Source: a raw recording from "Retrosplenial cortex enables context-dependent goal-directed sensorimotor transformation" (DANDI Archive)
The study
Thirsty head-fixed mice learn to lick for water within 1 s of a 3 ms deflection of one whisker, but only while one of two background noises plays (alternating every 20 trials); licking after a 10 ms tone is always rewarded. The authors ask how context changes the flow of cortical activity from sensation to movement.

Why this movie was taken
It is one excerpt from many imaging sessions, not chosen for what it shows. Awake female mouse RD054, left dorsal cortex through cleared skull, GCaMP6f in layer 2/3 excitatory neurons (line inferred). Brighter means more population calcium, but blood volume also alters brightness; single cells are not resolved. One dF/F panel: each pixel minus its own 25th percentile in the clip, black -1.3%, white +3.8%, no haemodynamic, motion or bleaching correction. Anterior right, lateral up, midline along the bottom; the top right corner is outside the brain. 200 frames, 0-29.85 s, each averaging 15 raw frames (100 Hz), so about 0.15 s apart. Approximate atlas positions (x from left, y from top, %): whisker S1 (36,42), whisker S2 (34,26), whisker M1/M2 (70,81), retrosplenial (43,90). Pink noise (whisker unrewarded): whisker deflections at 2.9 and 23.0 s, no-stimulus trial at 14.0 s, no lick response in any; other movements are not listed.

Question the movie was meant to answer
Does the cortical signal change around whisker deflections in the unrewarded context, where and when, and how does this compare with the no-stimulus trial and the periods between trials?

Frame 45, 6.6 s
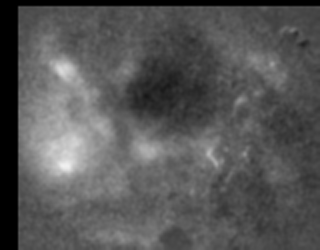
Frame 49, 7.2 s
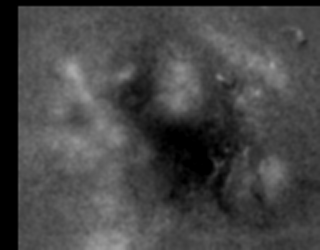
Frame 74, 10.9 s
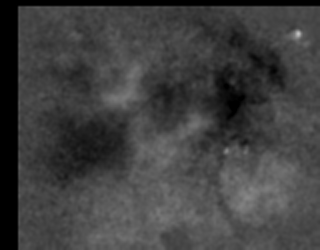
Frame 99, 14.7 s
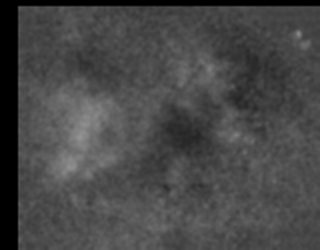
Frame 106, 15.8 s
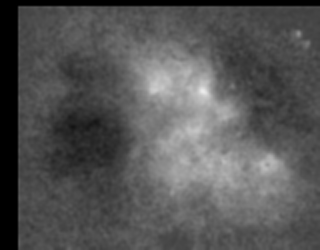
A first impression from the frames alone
A posterior ring with a quiet centre appears more than once, first as a lasting outline at 7.2-9.3 s. Seen: at 7.7 and 8.4 s thin raised strips run from lateral posterior cortex toward the back of whisker S1, with a separate medial arc, and together they enclose a quiet centre. Part of this outline is visible from 7.2 s and still faint at 9.3 s. A thicker ring forms at 15.3-15.5 s, and a compact low then fills its inside at 15.8-16.2 s. A less complete arrangement of foci around a gap appears at 22.9 s. The notes treated the ring as a single event at 15.5 s. Known: mouse higher visual areas border V1, and some rostral ones also receive whisker input. Inference: areas bordering V1 may be activated together while V1 itself stays quiet, perhaps with gaze, arousal or whisking. The roughly 2 s duration suggests maintained drive, or an outline left visible by a low in the centre. The centres may not coincide.

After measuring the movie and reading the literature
Visual cortex edge outlasts its quieting centre once
After one of four bursts of brightness over the back of one mouse's cortex, the interior of a patch that may be visual cortex dimmed while a thin V-shaped line along its front and side edges stayed brighter for about two seconds; blood-volume changes could have helped produce this, and a later ring only partly retraced the line.

The question is whether a posterior patch of mouse cortex can show a bright outline around a quiet centre, and whether it comes back. Two limits come first: no blood-volume, retinotopic or behavioural data are available, and the outline was seen clearly once.

That once is real. At 6.15 s, between trials, a large posterior patch brightens as a whole, slightly more inside than at its edge. The interior centre then falls from 2.6% to -0.3%, while lateral and medial limbs stay near 1.2-1.3%. From 7.5 to 9.3 s a narrow V, open at the back, stands above both sides in 13 consecutive frames. None of 2,977 displaced masks does as well in those frames, although the mask was drawn from them. It is complete only around 8.4-8.7 s. It survives seven choices of baseline.

Recurrence is weak. The 15.45 s ring shares the lateral limb (correlation 0.29, shifted controls at most 0.18), but lasts about two frames, its medial limb is not above its interior, and its low wanders. The foci at 22.9 s do not match. The outline follows 1 of 4 patch bursts here, 0 of 21 in the other GCaMP movies and 0 of 2 in the GFP movie.

What is the line? In this mouse it lies just inside the edge of a functional patch. Correlation falls steeply there in another session (better than 99.7% of relocated lines), but not significantly in this movie or in three other mice. Whole-patch bright or dark states stop at the same line in three of six inspected episodes. It avoids vessels. Calling the patch visual cortex is inference, and the reader's V1 centre is doubtful: the quiet centre is only about 0.8 mm behind atlas whisker S1, where rostral areas such as RL are expected, and caudal cortex is cut off.

Neural or vascular? The contrast is wholly slow; fast fluctuations are shared by rim and interior (correlation 0.96). So the fast calcium-like steps do not show the outline itself to be neural. A vascular shadow, at about 35%, fits the lag and slowness, and GFP signals are known to be uneven and comparable in size (PMC12119086). Against it, the shadow did not appear after other bursts, and the contrast began within 0.45 s.

The source paper does not treat this. Published maps already show the areas round V1 and their overlap with whisker cortex (PMC5218535; PMC12436497). I found no report of an edge outlasting its interior; a single uncorrected event is all that is new. Deciding tests: haemodynamic correction, a visual field-sign map, and many events aligned to pupil and whisker traces.

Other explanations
1. Haemodynamic darkening of the centre after the 6.2 s burst (0.35). For: no blood correction; contrast is slow only; 1-2 s lag; inside rises with the rim at 8.3-8.7 s. Against: appears after 1 of 4 bursts here and 0 of 21 in other GCaMP movies, though a generic shadow should recur; rim burst nearly as strongly yet did not darken; lateral minus inside grows 0.06 to 0.99 within f44-47 (0.45 s), mostly by inside falling; GFP contrast never exceeds 0.15, one other mouse.
2. Chance arrangement of separate foci (0.25, overlaps with 1). For: complete only at f57-59; nodes independent otherwise; other placements and times reach similar contrast in every movie, GFP included (up to 0.97 over 13 frames against 0.39). Against: limbs hold position about 2 s and lie along the same-mouse patch edge.
3. Vessels or skull (0.05). Vessel pixels 2.2% of rim, 4.0% of the area; correlation with same-mouse vessels 0.08, inside shifted range -0.15 to 0.11 (session alignment assumed).
4. Motion (0.03). Fixed place; corner unchanged at onset.
5. Percentile baseline, averaging or excerpting (0.05 as sole cause). Baseline changes size, not presence, except with the burst frame as reference. Averaging 15 raw frames cannot create a 13-frame outline. The excerpt is why n=1.
6. The quiet centre is rostral visual or parietal cortex rather than V1 centre (0.55 if the patch is visual): it is about 0.8 mm posterior to atlas whisker S1, and caudal cortex is cut off.

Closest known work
Nearest opened: PMC5218535 (passages): mouse retinotopic maps; LM, P, PM and RL surround V1, and visual maps extend into posterior barrel cortex. Same: areas round V1 abutting whisker cortex. Differs: stimulus-driven maps; left as new is only one spontaneous event in which an edge outlasts its interior.
PMC12436497 (opened, passages): RL has overlapping visual and whisker maps; ongoing activity before eye opening shows the same. Differs: no rim with quiet interior.
PMC5550430 (opened, passages): epileptiform and interictal events start as standing waves in V1 and matching points of higher areas. Same: fixed multi-area pattern. Differs: drug-induced, V1 active.
PMC12119086 (opened, passages): haemodynamic changes in GFP imaging are spatially uneven and comparable in size to activity signals; supports rival 1.
PMC5604087 (not opened, abstract only): aberrant events in some GCaMP6 lines, >10% dF/F; these are 1-3%.
Not found in searches 17, 18, 19, 24, 25, 28, 29, 33: a rim outlasting its interior in awake cortex.

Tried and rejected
Boundary-strength map: line not on the strongest borders. Locating whisker S1 from single trials in this mouse: too diffuse; clear foci near the atlas point only in RD047 and RD049. Four-node detector: passes in other GCaMP mice at scattered frames, so unspecific; its same-mouse hits are dark patches or vessel-dominated frames, no bright outline. Rim nodes as one network: rejected. Fast power (25% above 1 Hz against 0.7% in GFP) as proof of a neural outline: withdrawn, since same-mouse other session has only 6.8% and the fast part is shared by rim and inside. Recurrence at 22.9 s: rejected. First bandpass window included the left image edge, which inflates baseline correlations to 0.3-0.4; only values above shifted nulls are used.

